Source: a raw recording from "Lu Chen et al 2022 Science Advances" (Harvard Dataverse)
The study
Six head-fixed mice were imaged with a miniscope and a behaviour camera while air, heat or von Frey filament stimuli were given to the face, with full or no whiskers; other sessions used fibre photometry. The authors' code scores stimuli, whisking and wiping.

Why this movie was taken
It is one heat session of that collection, excerpted without selection for content, so it may be uneventful. Mouse c2h3 (C57, awake, on a wheel, whiskers trimmed off) expresses synapsin-GCaMP6f; one-photon imaging is of layer 2/3 barrel cortex around the C2 barrel. A halogen lamp heats the whisker pad for 4-5 s every 20-30 s; here it is on in frames 21-45 and 121-146. Large left panel: smoothed local dF/F, brighter = more calcium, broad background changes subtracted (black = each pixel's 30th percentile, white = +3.1%); vessel outlines there can come from motion or blood volume. Top right: raw fluorescence, half size. Bottom right: camera view, log contrast, nearly dark with the lamp off. 160 frames, 0.2 s each (mean of 4), 117.7-149.7 s of a 29-min recording. Brain panels are motion-corrected; contrast is fixed. Whisk cycles are not resolved, sub-second lags between camera and brain are unreliable, and pixel size is unknown.

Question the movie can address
Does local calcium activity, or the mouse's visible behaviour, differ between lamp-on and lamp-off periods, and where in the field?

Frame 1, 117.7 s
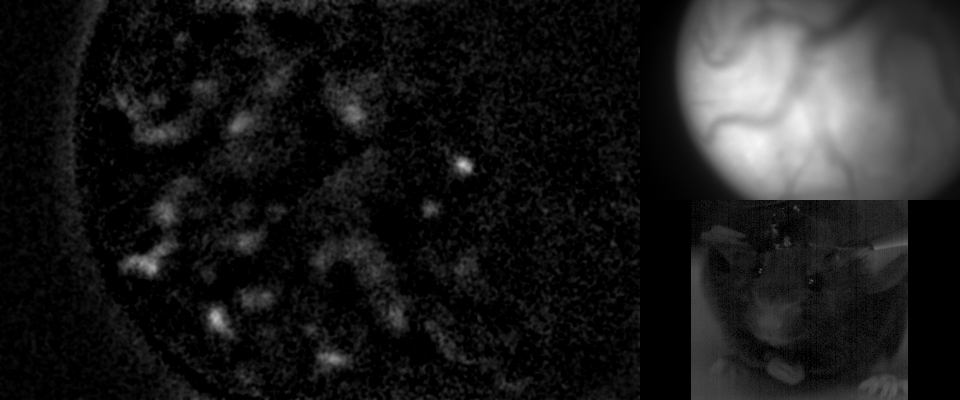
Layer 2/3 neurons of the mouse's barrel cortex are being watched through GCaMP6f, which brightens when spikes let calcium into the cell and so reports firing with a smear of a few hundred milliseconds. From other work, this cortex receives whisker-pad input through trigeminal afferents, the brainstem and the thalamus. Touch arrives in a map of one barrel per whisker, while skin warming, and noxious heat if the skin gets hot enough, reaches the brainstem through thermosensitive and nociceptive fibres. With the whiskers trimmed off, much of the usual touch drive is gone, so the lamp asks whether heating the skin recruits these neurons or changes what the mouse does.

The lamp is still off, and the cortex is already active: about a dozen small, separate spots stand above their own baselines, mostly on the side of the field where raw fluorescence is strongest. The compact ones are probably single neurons or tight clusters. The curved, elongated patches are less certain, since vessel motion or blood volume could add to them. This looks like sparse ongoing activity, against which any heat response must be judged. The mouse faces the camera with its forepaws low, away from its snout, so it is not wiping at this instant; one frame cannot show whether it is whisking or running.

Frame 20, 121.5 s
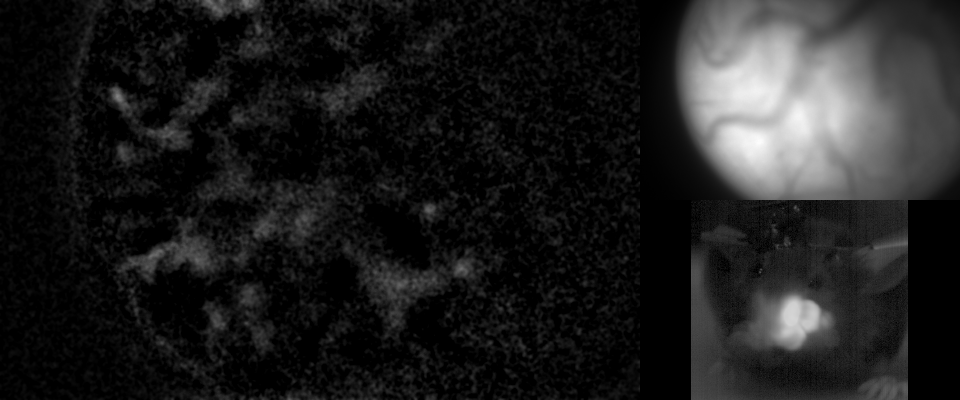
The neurons' ongoing firing mostly died down before any heat arrived. The isolated bright spot farthest from the edge of the window, probably one cell or a tight cluster, faded within about a second, a plausible GCaMP6f decay, and several other compact spots followed. Curved bands then stood out along vessels visible in the raw image, which strengthens the earlier doubt: they probably reflect blood volume or slight brain movement more than spikes.

The mouse rests its forepaws beneath its chin, almost motionless, until 121.3 s. In the next 0.2 s the first, still weak lamp light falls on the rounded toes of forepaws already raised over the snout. The lift therefore starts after nearly four seconds of stillness and together with the light, too early for the skin to have warmed much.

In the same last 0.6 s, the vessel bands weaken and diffuse patches appear in the middle of the field. A small spot appears beside one patch at 121.3 s and a second close by at 121.5 s. New local firing is possible, but so is movement-related signal, and neither can yet be a response to warmed skin.

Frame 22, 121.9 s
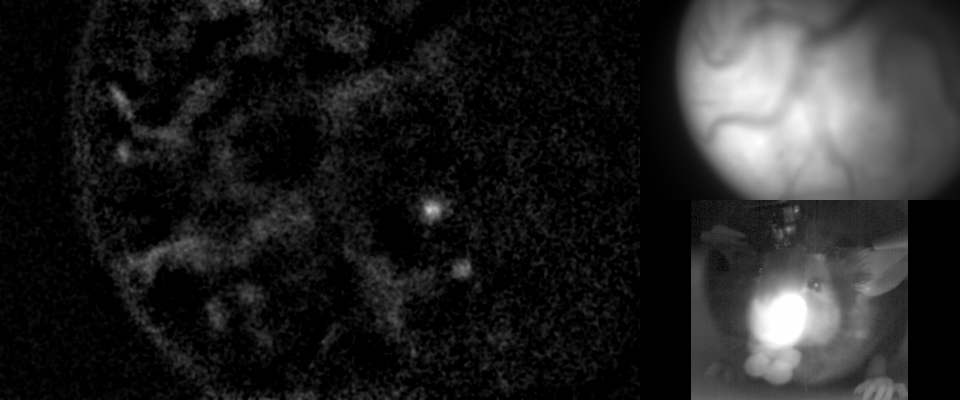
The mouse brings its forepaws back down from its snout within about 0.2 s, so its first contact with the face is brief. The toes that caught the first light at 121.5 s now hang beneath the chin. The animal had been resting with its paws clasped until then, so this was the start of a bout, not a stroke within one already running. The light itself, a cue that came with it, or chance could have triggered it; the lamp now lights the exposed side of the snout fully, but it has had little time to warm the skin.

Meanwhile one isolated compact source brightens over all three frames, as expected when one neuron, or a tight cluster, fires repeatedly and GCaMP6f accumulates signal. Its rise began at about 121.5 s, and that of its nearby partner at 121.3 s, so a response to warming is unlikely to have started either. The partner now only holds or fades slightly, so this is selective firing rather than a field-wide response. Paw contact, movement-related arousal or chance activity are better candidates. The window's rim also brightens, suggesting slight brain movement, which makes the diffuse bands poor evidence of firing.

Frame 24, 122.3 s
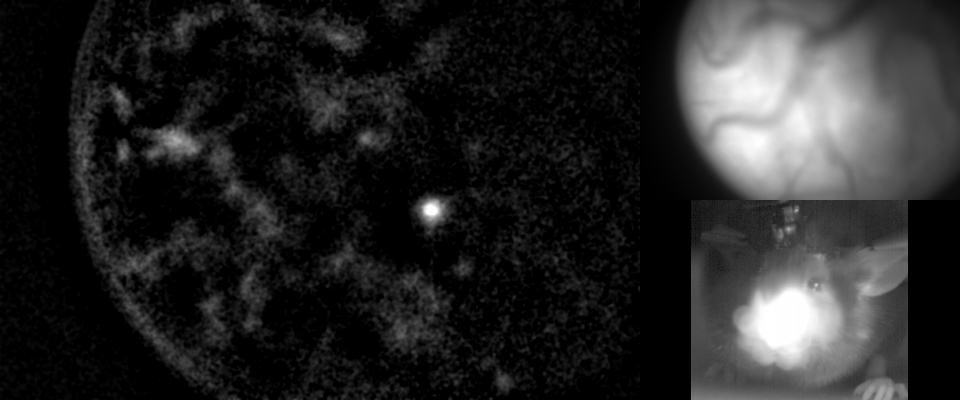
The mouse brings its forepaws back up to its snout within about 0.2 s and keeps them there. Rounded toes leave the chin, show outside and beneath the lit snout, and overlap the heated skin. This second lift in under a second fits a bout of repeated wiping that began as the lamp came on. Glare hides how the two forepaws share the strokes. The separate toes low on the wheel have not moved since the start, so they probably belong to a hindpaw and say nothing about one-sidedness.

In the cortex, the isolated source brightens again, then holds with its core near the display ceiling, so further rise could be hidden. Its neuron or tight cluster is probably still firing, since GCaMP6f would otherwise start to fade, while its partner weakens. A fainter compact spot appears nearer the middle of the field and may be another cell. The patch beside the vessels near the window's edge also strengthens, but the rim does too, so brain movement is a rival explanation. Heat and paw contact now overlap, so neither can be singled out as the drive.

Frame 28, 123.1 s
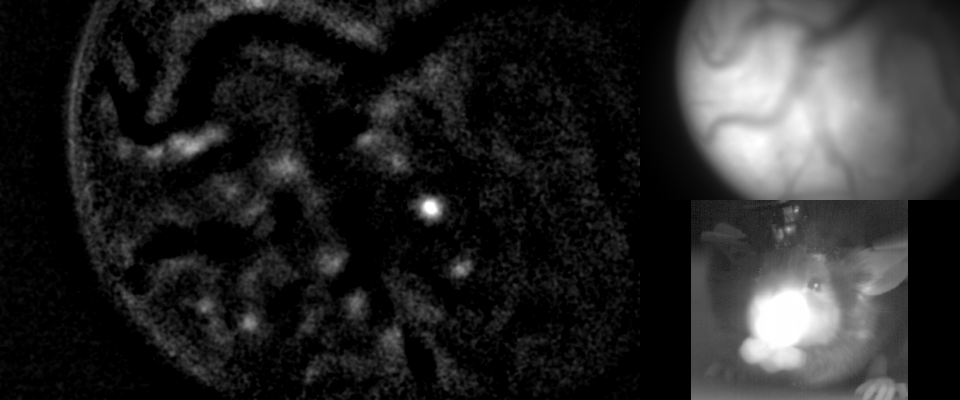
The cortical activity is no longer confined to one selective source. Over about 0.6 s several compact spots brighten or appear between the isolated source and the window edge, probably different neurons or tight clusters starting to fire. The isolated source dips briefly and then recovers, consistent with a second burst, and its faded partner brightens too.

The mouse keeps wiping: its toes spread to both sides of the snout at 122.7 s, cover it at 122.9 s and drop beneath it by 123.1 s, which fits both forepaws stroking together. The recruitment could reflect paw contact, movement-related arousal, or heat more than a second into the stimulus.

The vessels now stand out as dark bands with bright flanks, and they begin to darken in the raw image too, a little over a second after wiping began. A broad neuropil calcium rise would leave non-expressing vessels dark after background subtraction, but it would not deepen them in raw fluorescence, so increased blood volume is the simpler start of an explanation, with brain movement still possible. The elongated patch sharpening along one vessel is therefore poor evidence of firing; the separate round spots are better.

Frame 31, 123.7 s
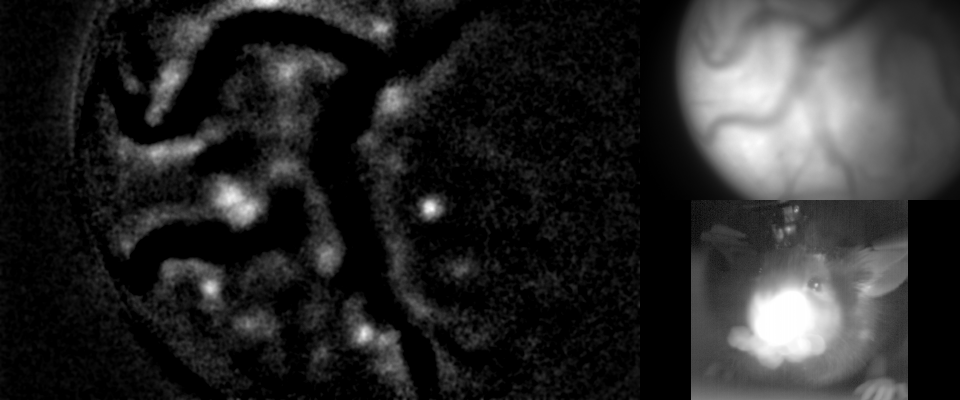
The neurons between two vessels near the window edge are now the most strongly recruited: a faint patch there brightens at every step for 0.6 s and resolves into two touching lobes. GCaMP6f would begin to fade within this time after a single brief burst, so two cells or tight clusters are probably firing repeatedly. Meanwhile the isolated source dims slightly and its partner fades, so activity is shifting between groups rather than rising everywhere. Smaller spots near the vessels also strengthen.

The vessels darken further, their flanks brighten, and whole-field raw fluorescence falls instead of rising. In the raw image the vessels also look a few per cent wider as well as darker. Dilation bringing in more light-absorbing blood fits this better than neuropil calcium alone, and better than simple defocus, which would make them wider but paler. Movement such as face touching and whisking is known to dilate cortical vessels (PMC8802326 reviews this for fidgeting), though small shifts of the vessels leave some brain movement possible.

The mouse keeps wiping, with pale lobes spread along both sides of the lower snout as both forepaws work. About two seconds into heating, warmth, contact and arousal still overlap.

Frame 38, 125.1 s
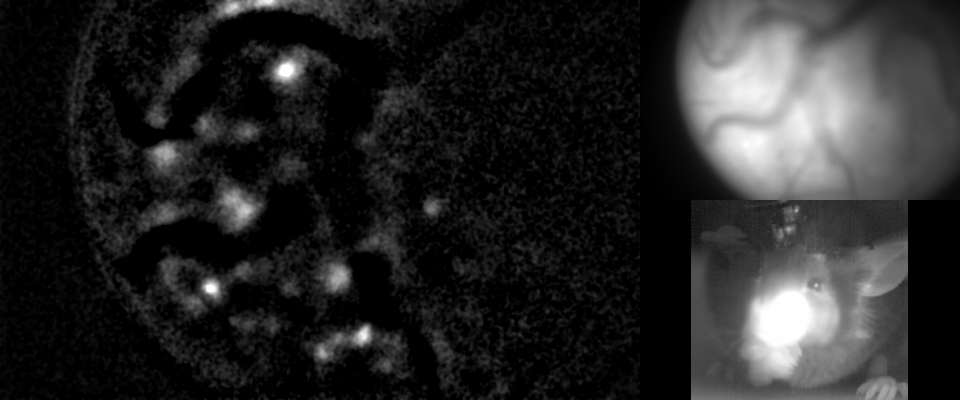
Cortical recruitment peaks about 2.5 s into heating, then the active set of neurons changes over while the broad signal around the vessels subsides. At 124.1-124.3 s the two-lobed group, a source near the window edge and one beside the lowest part of the central vessel all stand near the display ceiling together. The two-lobed group then fades steadily, as expected when its firing slows and GCaMP6f signal decays. The isolated source, the first to respond strongly, fades to a faint remnant. Meanwhile a compact source beneath the large curved vessel climbs over about a second and stays bright, and the one near the window edge dims only slightly.

The vessel flanks fade as these compact sources persist, which argues that the spots are local firing rather than the same motion or blood-volume signal. Along the central vessel, the diffuse patch I distrusted fades, and a rounder spot emerges slightly farther along, probably a different cell.

The mouse keeps cycling its forepaws from beside the snout to beneath it, so sustained wiping still accompanies the heat. Heat, self-touch and arousal remain possible drives; the changing membership fits neurons tuned to different phases or simply ongoing variability.

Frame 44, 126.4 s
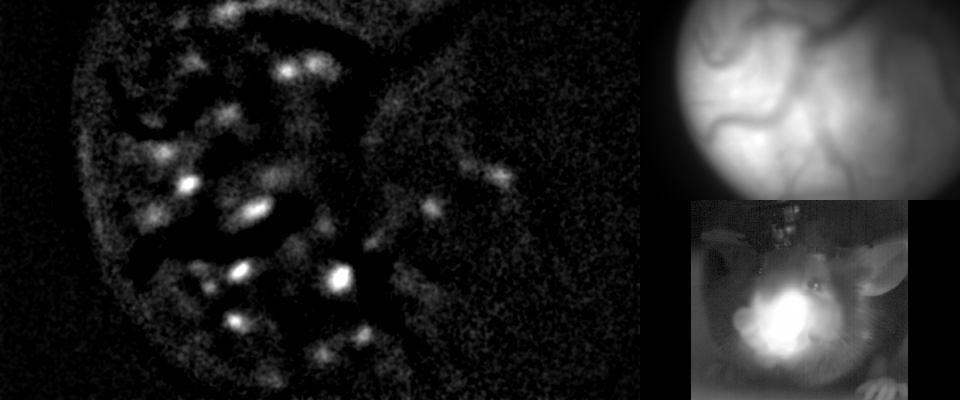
The cortex recruits a second wave of compact sources, nearly as large as the one about two seconds earlier, late in the heating when the skin has probably warmed most. From about 125.5 s, at least four sources between the vessels brighten step by step, and some near the display ceiling. Rises lasting most of a second imply repeated firing. The turnover continues: one bright cell or tight cluster near the window edge fades as its neighbour rises, and the source beneath the large curved vessel dims as an adjacent one appears. The isolated source partly recovers, with new activity nearby.

The two-lobed group gives way to an elongated source against a vessel; a different cell may be taking over, though the vessel could be shaping its outline.

The mouse holds its paws under its chin at 125.3-125.8 s, swings them outside the snout at 126.0 s, then brings them back over the heated face. Wiping therefore persists, so heat, self-touch and arousal remain confounded. Compact activity is about twice as strong as in the first second of the movie, and further above the lull just before the lamp. A wave that builds while the paws are briefly lowered is harder to assign to touch alone, but one bout cannot separate the drives.

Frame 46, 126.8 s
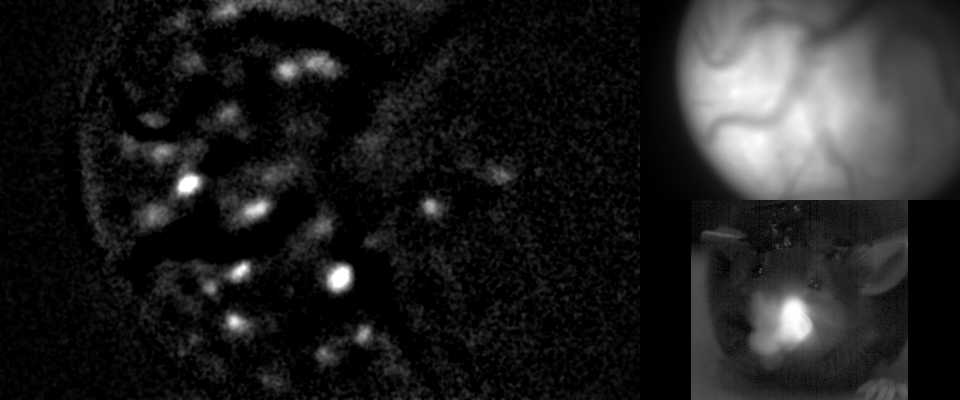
The lamp is now probably switching off. Its light on the face shrinks over both steps to a small area of the snout, at about the scored offset. Skin gives up heat slowly, so its thermosensitive afferents may keep firing after the light fades, and lamp-off is not yet a clean baseline.

The active neurons do not shut down together. The cell or tight cluster near the window edge between the vessels strengthens, and the brightest one, beside the central vessel, holds near the display ceiling. The elongated source and its neighbour across the vessel fade, as does the source farthest from the edge. GCaMP6f decay could explain these fades, while the steady sources probably still fire.

The mouse's wiping continues through the dimming: pale lobes appear on both sides of the snout, then one remains below it. This supports two-pawed strokes, though the paws are hard to separate in this light. Self-touch therefore remains a possible drive alongside residual warmth.

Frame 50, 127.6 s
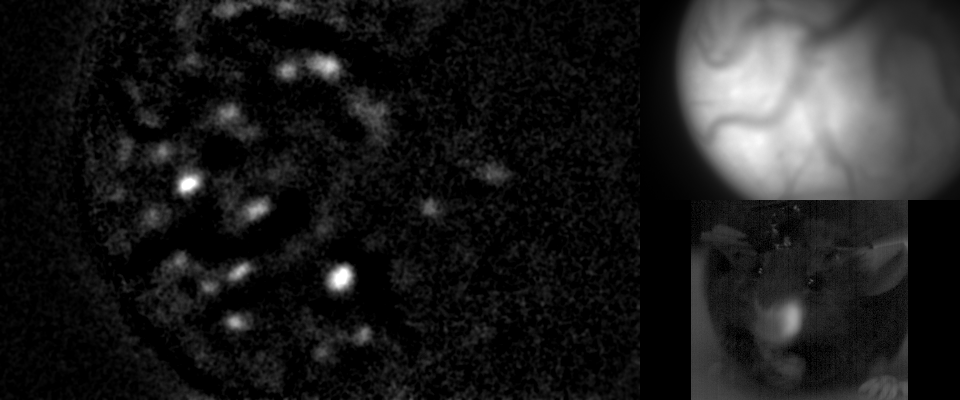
The mouse at least pauses its wiping as the lamp dies away: its forepaws slide from beside the snout to beneath the chin by 127.0 s and stay there to 127.6 s, similar to the longest rests between earlier strokes. The snout keeps dimming without an obvious paw across it, confirming lamp-off, though low light could hide a brief touch.

The cortical population quietens unevenly. Several compact sources, including the isolated one and those below the large curved vessel, fade gradually over about 0.8 s, as expected if firing slows and GCaMP6f signal decays. The brightest cell or tight cluster, beside the central vessel, stays near the display ceiling, and one near the upper vessel brightens. Continued firing without visible paw contact makes self-touch a less complete explanation, but residual warmth and ongoing activity remain possible, and saturation could hide a slow decay. The rim fades as the paws settle, so the brain may be shifting too, making the new diffuse patch doubtful.

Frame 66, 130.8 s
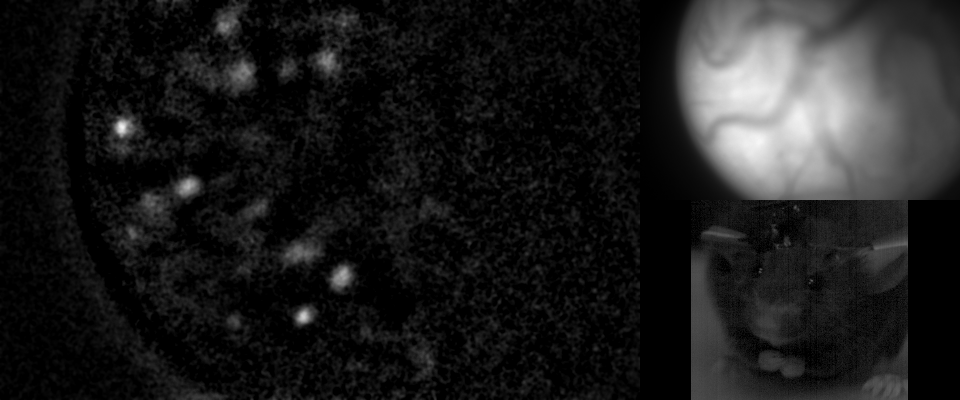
The mouse settles only after another bout of face contact, so the rest at lamp-off was a pause within the wiping. Both forepaws spread across the snout at 128.2, 128.6, 129.0 and 129.4 s and come together beneath it in between, a rhythm of roughly two to three strokes per second at this sampling. Two distinct forepaws then meet under the chin and stay there from about 129.8 s. Wiping outlasting the light could reflect lingering skin warmth or a grooming bout running its course.

The cortical population thins as the paws settle, but stays active. The two brightest sources, beside the central vessel and near the window edge, fade over about two seconds, which suggests firing that tapers rather than stops abruptly. Meanwhile, a cell or tight cluster near the former peaks around 129.0-129.6 s, and another by the window edge keeps strengthening while the paws rest. Neither lamp light nor paw contact is therefore needed for every event. The dark vessel bands weaken as wiping ends, fitting vessels that slowly return from a dilated state, with motion or arousal-linked neuropil signal as alternatives.

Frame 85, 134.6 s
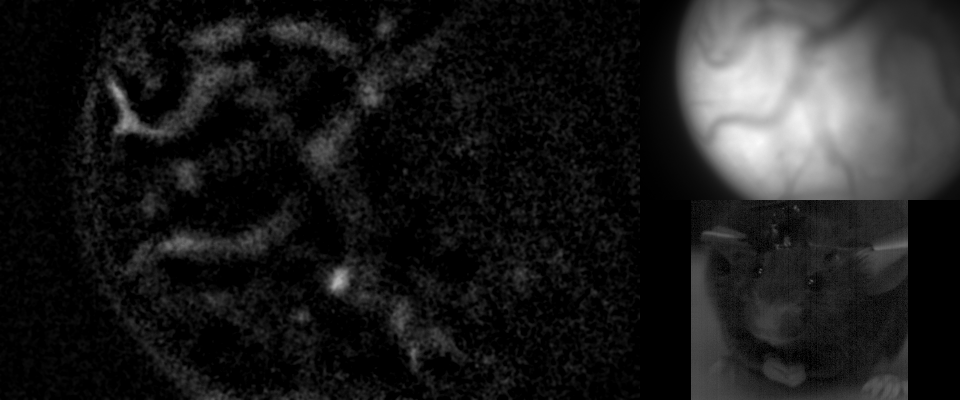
The cortex quietens further as the mouse rests in the dark, with both forepaws beneath its chin and no visible wiping, about eight seconds after lamp-off. Most compact sources fade. Near the window edge, one cell or tight cluster sharpens beside its neighbour at 131.4 s, then both weaken over one to two seconds. Two sources deeper into the field fire briefly at 133.0-133.2 s. One in the lower middle persists and peaks at 134.0 s, probably a fresh burst, so some neurons fire strongly without lamp or paw contact.

The vessels themselves now brighten, the reverse of their darkening during wiping, and in the raw image they are shallower than when the paws were moving. Vessels narrowing again as movement and arousal drop would do this, as could falling neuropil calcium around them. The bands appear at 132.0-132.6 s, partly lapse at 133.2-133.4 s and return to their strongest at 134.6 s while the rim changes with them, so slight brain or focus shifts may contribute. Hidden running or postural movement remains possible.

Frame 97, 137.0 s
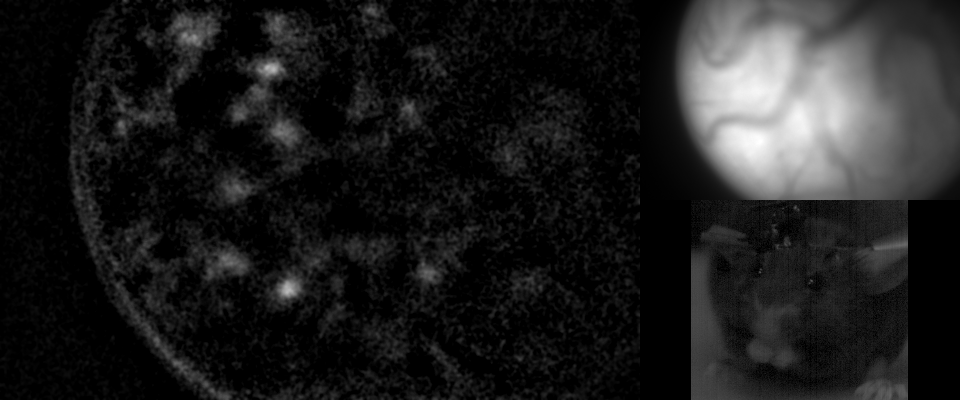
The mouse begins wiping again in the dark, about nine seconds after lamp-off. Both forepaws rest beneath the chin until about 136.0 s, spread across the snout at 136.2 s, drop together, and return to its lower side by 137.0 s. Light is therefore not needed for a bout, though lingering irritation cannot be excluded; spontaneous grooming is probably enough.

The cortical active set changes with it. The long-lasting lower-middle source fades over two seconds, while a neighbour toward the window edge appears around 136.2 s and strengthens to become the brightest. Another near the upper vessels brightens over the last two steps, and several more emerge by 137.0 s. Different neurons or clusters are probably firing as wiping resumes, driven by self-touch, movement or arousal, which weakens a heat-only account of the earlier recruitment.

The vessel bands weaken, return at 136.2 s and fade again as the strokes continue. Their renewed fading begins within about a second of the first stroke, as it did in the lit bout, so blood volume following movement is plausible, with brain motion a rival.

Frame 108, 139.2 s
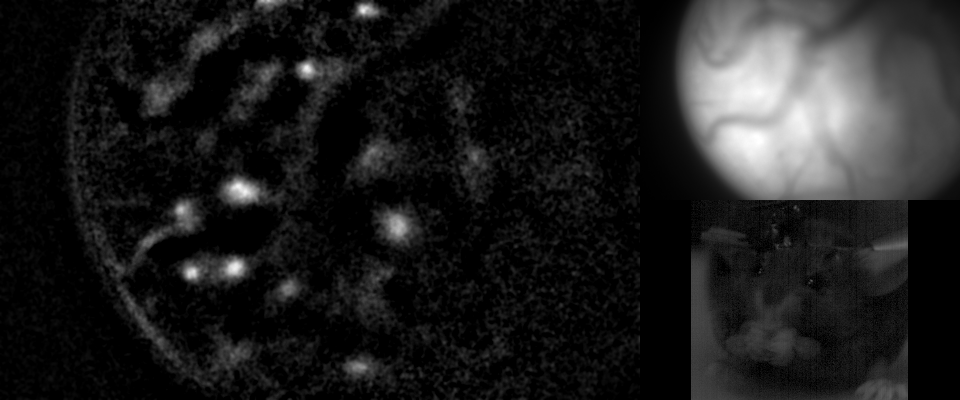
The mouse's barrel cortex becomes broadly active again, but in the dark about 12 seconds after lamp-off, so light is not required for this kind of state. The recruitment is little more than half as strong as the peak during the first heating, when wiping and heat coincided, so added heat drive there is not excluded. The wiping bout is clearly two-pawed: the forepaws meet beneath the chin at 137.4 s, spread across the snout at 137.8-138.2 s, drop by 138.4-139.0 s and spread again at 139.2 s.

A different set of neurons or tight clusters takes over during these strokes. One between the vessels climbs from 137.0 s and stays bright from 138.2 s, implying repeated firing. Others ignite in turn near the upper vessels and beyond the central vessel, while the earlier brightest source fades. The staggered onsets argue against a single shared motion signal; self-touch, movement or arousal could drive them.

The vessels darken again with bright flanks, repeating the pattern seen during lamp-on wiping, and in the raw image some are again both darker and slightly wider around 138.6-139 s. Movement-linked dilation fits this best; brain motion could still contribute, especially to the curved streak near the window edge.

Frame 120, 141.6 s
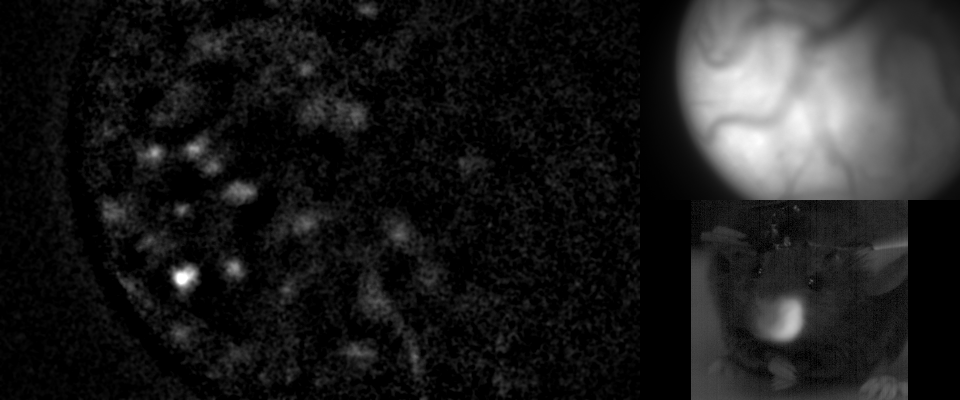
The mouse ends its dark wiping bout before the second heating period. Its forepaws spread across the snout at 139.6 s, drop beneath the chin by 140.0 s and stay there. When the lamp lights the snout at 141.6 s, both the lit skin and the lowered paws are visible, so this trial starts without the face contact that confounded the first.

The cortex quietens only partly beforehand. The strong source between the vessels and the one beyond the central vessel fade over one to two seconds, as expected if firing tapers off. Meanwhile, a group below the upper curved vessel starts to brighten at 139.8-140.0 s and resolves into separate spots by 140.4 s, a source far beyond the central vessels peaks at about 140.6 s, and a cell or tight cluster near the window edge climbs to the display ceiling by about 141 s. These rises begin with the last stroke or just after it, continue with the paws down, and precede the light, so heat did not start them; the end of self-touch, lingering arousal or spontaneous firing could. The vessel flanks weaken and the rim darkens, probably partly from brain movement, making the new streak along the lower vessel doubtful.

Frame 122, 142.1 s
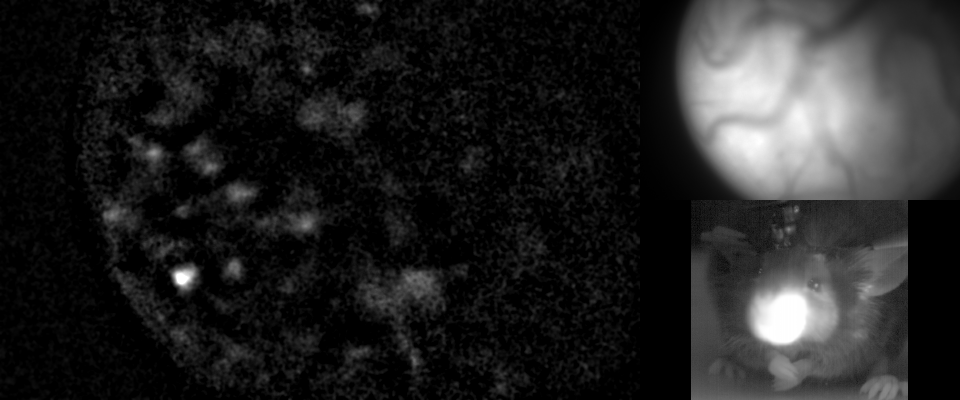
The mouse lets the first half-second of heating pass without wiping. Its forepaws stay together beneath the chin as the lamp climbs to full brightness on the snout, so early light alone does not trigger a stroke. The skin has had little time to warm, which leaves a later response possible.

The cortex largely carries on its pre-lamp activity. The cell or tight cluster near the window edge stays at the display ceiling, while its neighbour and the group below the upper curved vessel fade, as expected when GCaMP6f signal decays after firing slows. One source in the middle of the field brightens modestly, but no compact source shows the strong early rise seen in the first trial. That weakens a rapid heat account of the earlier rise and makes paw contact or chance activity more plausible.

A broad patch also grows beside the lower central vessel over both steps. Local neuropil calcium could produce it, but its diffuse shape and the simultaneous rim change make brain movement or blood volume strong rivals.

